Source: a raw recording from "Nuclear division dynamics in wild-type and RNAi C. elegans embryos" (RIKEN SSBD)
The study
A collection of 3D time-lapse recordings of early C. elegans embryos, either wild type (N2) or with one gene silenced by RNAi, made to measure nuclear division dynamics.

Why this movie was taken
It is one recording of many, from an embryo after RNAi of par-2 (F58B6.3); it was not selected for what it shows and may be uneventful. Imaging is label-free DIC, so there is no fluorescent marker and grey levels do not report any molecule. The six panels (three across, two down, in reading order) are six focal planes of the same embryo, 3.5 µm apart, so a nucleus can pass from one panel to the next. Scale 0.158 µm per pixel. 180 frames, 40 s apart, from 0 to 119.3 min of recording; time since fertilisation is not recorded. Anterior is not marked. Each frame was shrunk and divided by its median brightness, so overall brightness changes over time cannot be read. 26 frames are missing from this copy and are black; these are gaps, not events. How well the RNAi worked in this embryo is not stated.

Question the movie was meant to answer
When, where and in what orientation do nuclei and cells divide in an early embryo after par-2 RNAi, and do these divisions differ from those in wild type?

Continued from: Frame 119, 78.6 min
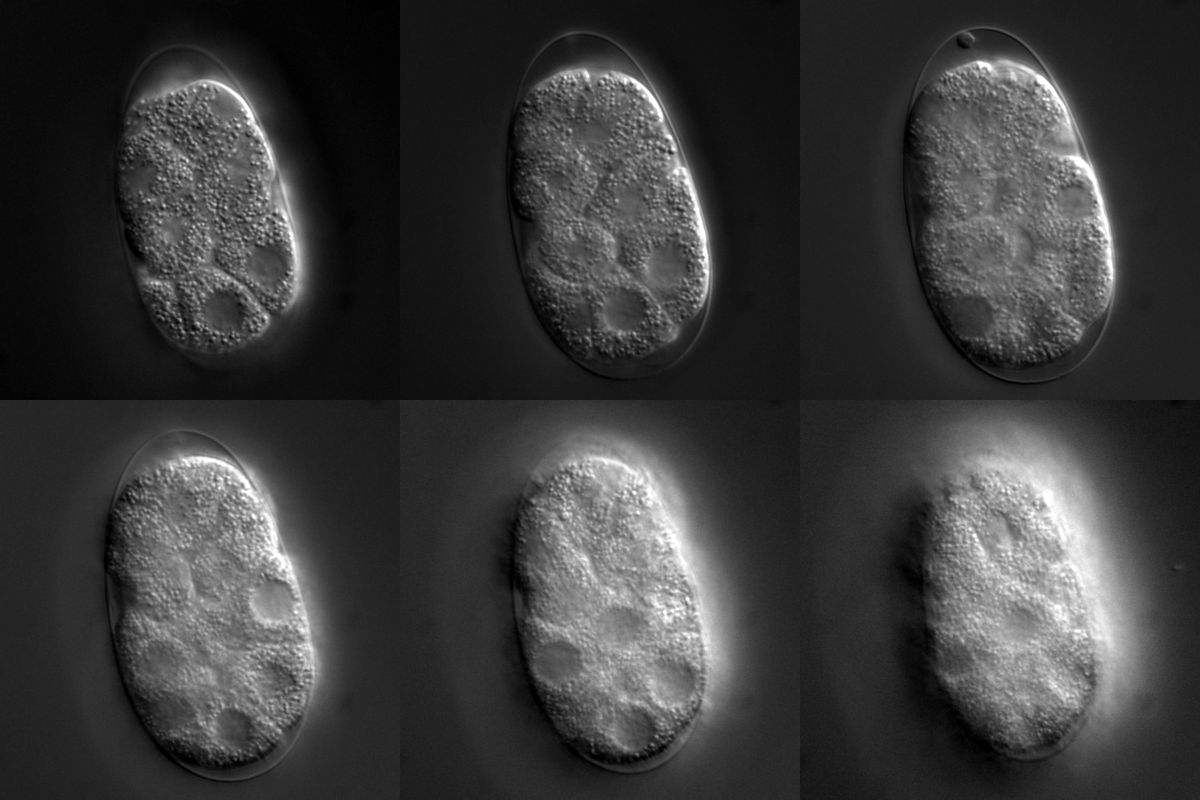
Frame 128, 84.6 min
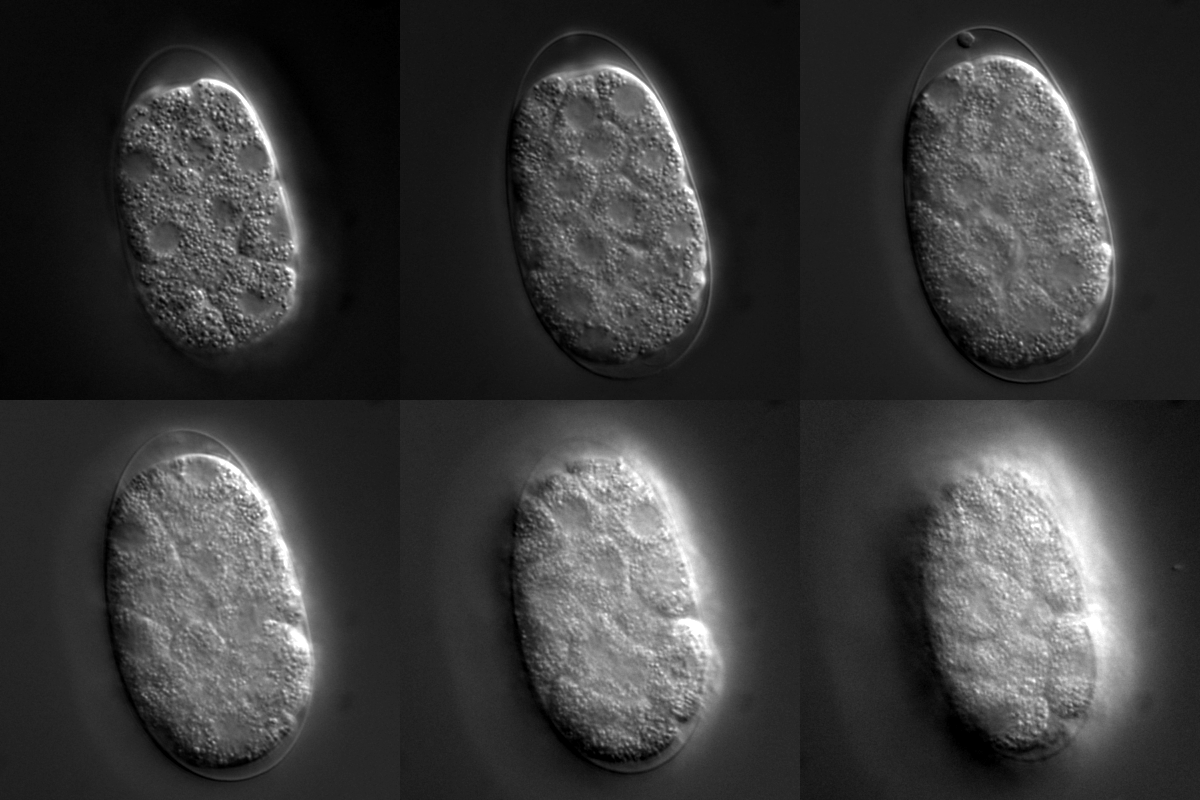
The embryo carries its fifth mitotic round backward along the axis: anterior cells finish as posterior cells enter. At 80.0–80.6 min small clear discs reappear in shallow and deep anterior cells, and by 84.6 min many are crisp nuclei, probably as new envelopes import protein. A deep left anterior cell bulges at 80.6 min but settles by 81.3 min, consistent with mitotic rounding that relaxes.

The posterior nuclei stay distinct until about 81.3 min. The shallow polar one is lost by 82.0 min; the right posterior and deeper flank nuclei blur at 82.6 min and are gone by 84.6 min, probably through envelope breakdown, and the deep central nucleus is lost over the same interval. The lag behind the anterior cells is thus roughly 4–6 min, longer than in earlier rounds, which supports residual cell-cycle asymmetry that accumulates, though lineage remains unproven.

Oblique boundaries sharpen between deep posterior cells at 82.6 min, and by 84.6 min a strong right posterior cleft outlines a bulging cell. Rising mitotic tension probably rounds it away from its neighbours; a cytokinetic furrow is possible, but its daughters are not yet traceable.

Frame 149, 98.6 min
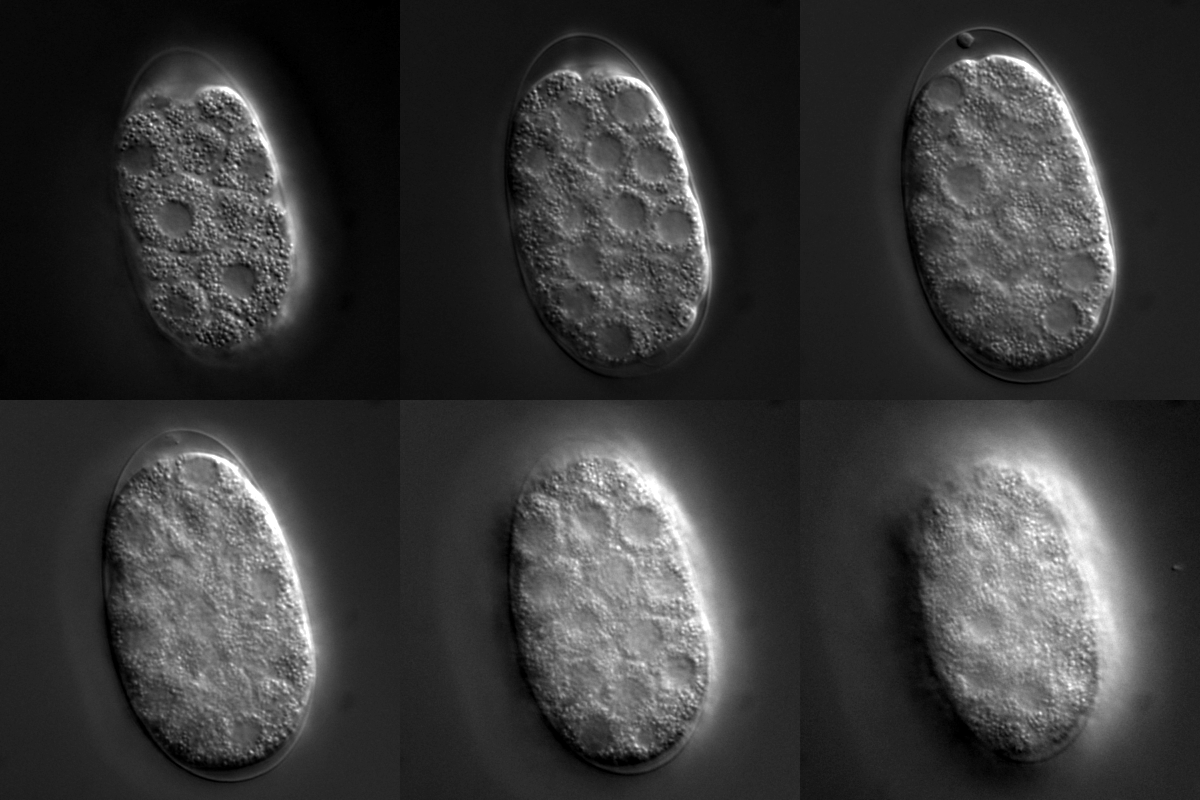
The embryo completes its fifth mitotic round and settles into a long interphase. The posterior cells follow the anterior ones: clear discs return there by 86.6 to 89.3 min, probably as envelopes re-form and import protein. The right posterior bulge flattens over the same interval, fitting mitotic tension giving way to adhesion, though that cell's daughters cannot be paired with confidence. By 98.6 min well over twenty crisp nuclei, about 5 µm wide, occupy the planes; nuclei keep getting smaller as the cells do.

The cycle is also slowing. The clearest anterior nuclei have stayed intact for about 18 min since 80 min, against roughly 14 min in the previous interphase and 9 min at four cells. In wild type, cycles also lengthen as cells shrink, partly through longer S phase, so this slowing does not mark par-2 loss.

A right mid-flank cleft opens at about 89 to 96 min, then shallows, while an anterior notch deepens. With many nuclei intact, cortical repacking is more likely than cytokinesis. No cell visibly ingresses, but the blurred central planes could hide it.

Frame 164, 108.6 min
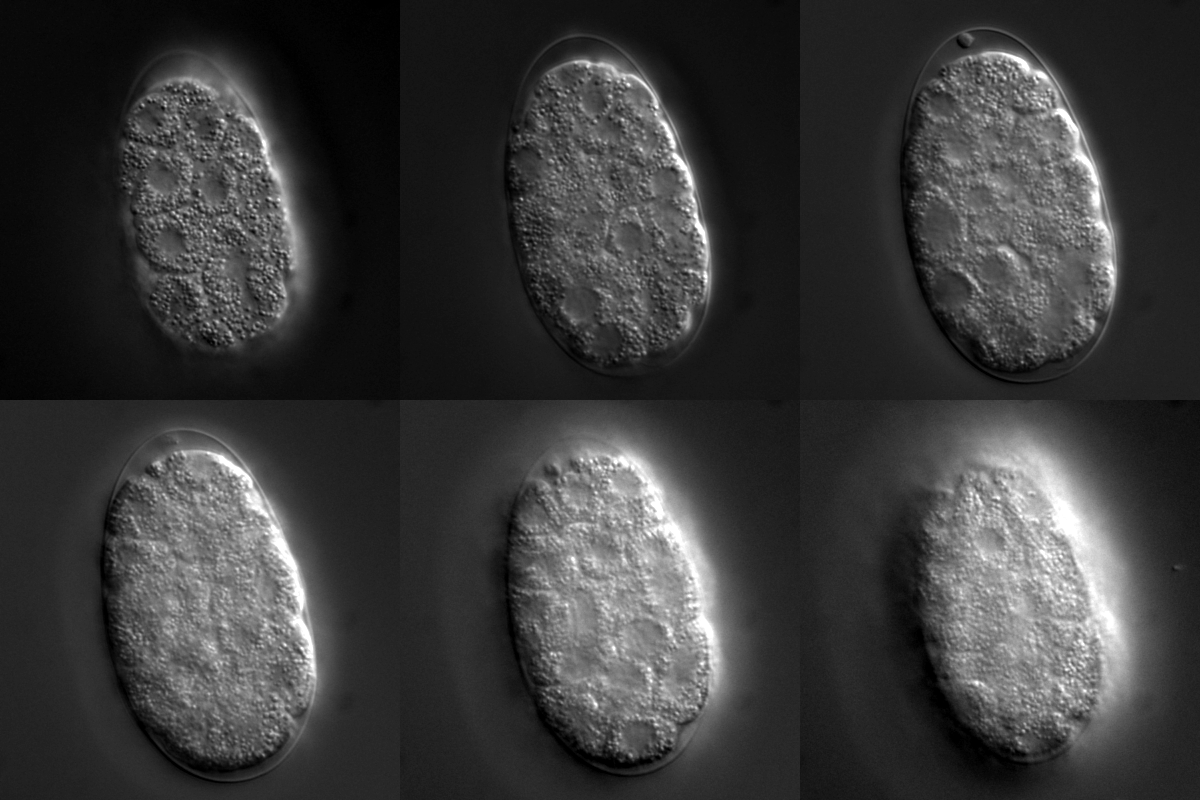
The embryo runs its sixth mitotic round, again with many anterior cells ahead of the posterior ones. Most anterior nuclei are still visible at 100 to 102 min, but by 104.0 min the shallow anterior and mid-flank nuclei have lost their discs, probably through envelope breakdown, while several posterior nuclei stay crisp. Small paired discs appear in the shallow anterior plane by 106.0 to 106.6 min and are clearer by 108.6 min, as daughters probably rebuild envelopes. The shallow right posterior nucleus has by then given way to an elongated clear zone, probably its spindle region.

The lag is at least about 3 to 4 min, and a few posterior and flank nuclei are still intact, so residual cell-cycle asymmetry persists. The anterior interphase that began near 80 min therefore lasted roughly 22 min, the longest so far.

The anterior notch flattens by 105 to 106.6 min as the right flank becomes scalloped, and a deep anterior cell bulges briefly at 104.6 to 105.3 min. Mitotic tension probably rounds cells individually; some clefts may be furrows, but division axes cannot be read reliably in this crowded embryo.

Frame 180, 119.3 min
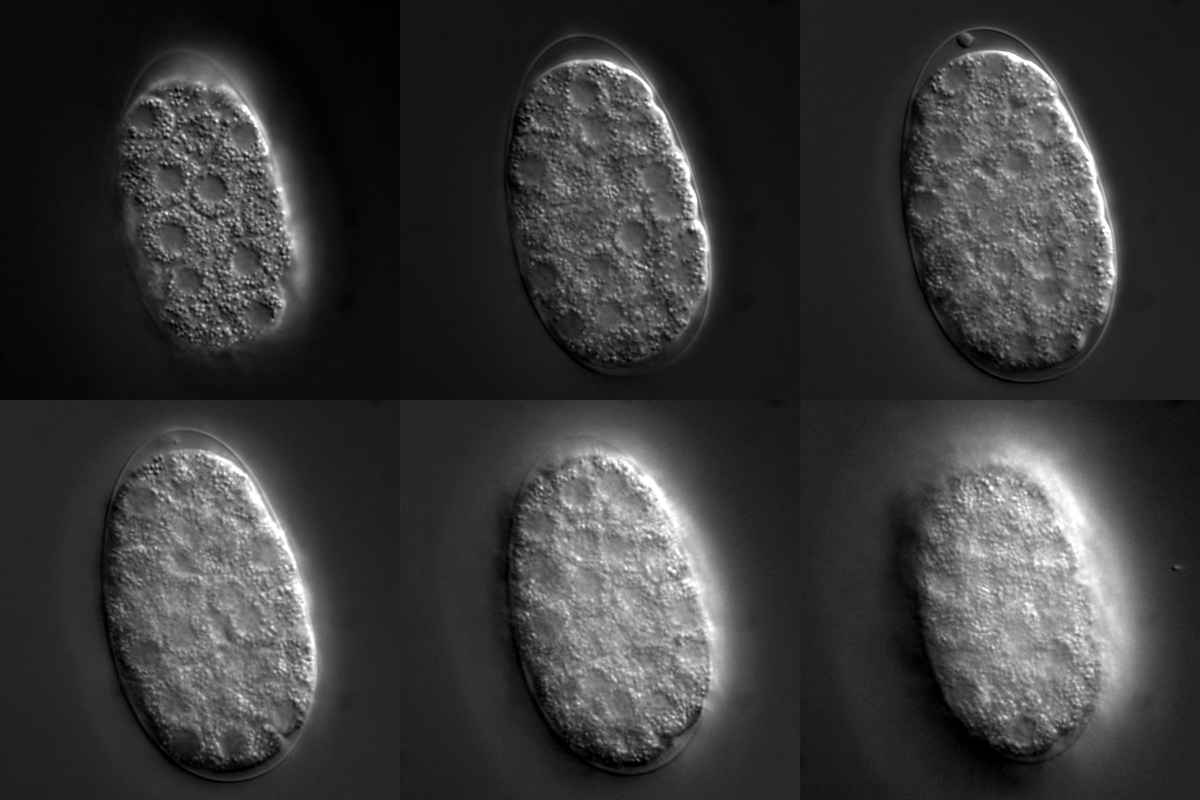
The embryo completes its sixth mitotic round as the posterior cells catch up with the anterior ones. The large posterior and left mid-flank nuclei still intact at 108.6 min lose their discs by about 110.6 to 112.0 min, probably as their envelopes break down. Smaller discs appear there by 114 to 116 min, while shallow anterior nuclei visible since about 106.6 min stay intact throughout. The lag is thus roughly 5 to 7 min, so residual anterior–posterior cell-cycle asymmetry persists.

A deep left posterior cell bulges from about 109.3 min, is still rounded at 114.0 min and settles by about 116 min, and most scallops on the right flank flatten, fitting mitotic tension giving way to adhesion. A right posterior cleft remains, so that cell may be late or simply repacking. No ingression is visible, though the deep planes are too hazy to exclude it.

Overall, the early transverse, near-synchronous divisions favour par-2 loss, while the growing posterior lag suggests incomplete equalisation, perhaps through partial knockdown or through LGL-1, which acts redundantly with PAR-2 (PMC5062000). Without tracked lineages this remains tentative.

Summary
The zygote uses actomyosin flow and PAR proteins to set an axis, microtubules to place its spindle, and cell-cycle regulators to time its daughters. Its cortex ruffled and formed a lopsided pseudocleavage furrow (2–7 min), and the pronuclei met at mid-embryo by 8.7 min, then turned side by side. The first spindle lay along the long axis, and cytokinesis finished by about 18 min, giving nearly equal cells, each with one large nucleus at 23.3 min.

Both cells divided transversely and together (26.7–30.7 min). The crossed pairs then slid into a near-rhomboid. All four entered mitosis within about a minute (42.0–42.7 min), making eight interphase nuclei by 48.7 min, and the cluster then pitched inside the eggshell. Further rounds at about 58–64, 77–89 and 103–116 min mostly began in anterior cells and ended in posterior ones. Cells rounded around mitosis and pressed together again afterwards, probably as cortical tension rose and fell against adhesion. Interphases lengthened and nuclei shrank, leaving many small nuclei at 119.3 min.

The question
Partly answered. The first division was longitudinal (13.3–18.0 min), with the anterior cell taking about 53–54% of the length but only half the mid-plane area, against about 60% of the area in a wild-type recording of the same collection. The second divisions were both transverse, with no measurable lag (26.0–30.7 min). In two wild-type recordings, P1's nucleus is still intact as the AB spindle forms, and P1 divides lengthwise, so this is the strongest evidence for par-2 loss. Four-cell mitoses were also compressed to about a minute, against about 6 min between the first anterior cell and the polar cell in one wild-type embryo, and no spindle lay mainly along the long axis (42.0–48.7 min), unlike wild-type EMS. From 58 min posterior cells lagged increasingly, so equalisation looks incomplete. Later orientations are mostly unreadable because many divisions run through depth. Knockdown strength is unknown, anterior is inferred from a polar body, and the wild-type comparison rests on very few embryos.

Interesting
1. The posterior lag grew from none measurable at two cells and under a minute at four to about 2 min in the fourth round, 4–6 in the fifth and 5–7 in the sixth. Residual asymmetry may accumulate, through partial knockdown or LGL-1, which acts redundantly with PAR-2 (PMC5062000), or lineage-specific timing may arise later. In a second par-2 RNAi recording the nuclei followed entered the fifth round within about 2 min of each other, so the lag may vary between embryos. I am fairly sure of the lag, but not its cause. Lineage tracing with a histone marker, plus PLK-1 imaging in par-2 nulls, would test this.

2. The eight-cell cluster turned inside the eggshell (48.7–52.0 min), with shallow and deep nuclei moving in opposite directions. Uneven cortical tension or repacking could drive it. The turn is clear; its driver is unknown. Myosin and membrane imaging, cortical ablation and uncompressed mounting could separate these causes.

3. Anterior interphases lengthened from about 9 min at four cells to 12, 14 and 22 min in the next three cycles, while nuclei shrank from 8–9 µm at two cells to about 5 µm at 98.6 min. Wild-type cycles also lengthen as cells get smaller, partly through longer S phase (PMC4309120), so cell size may set both even with altered polarity. The trend is convincing; causation is not. Comparing cell volume with S-phase length, using PCNA, in small and large embryos would test it.

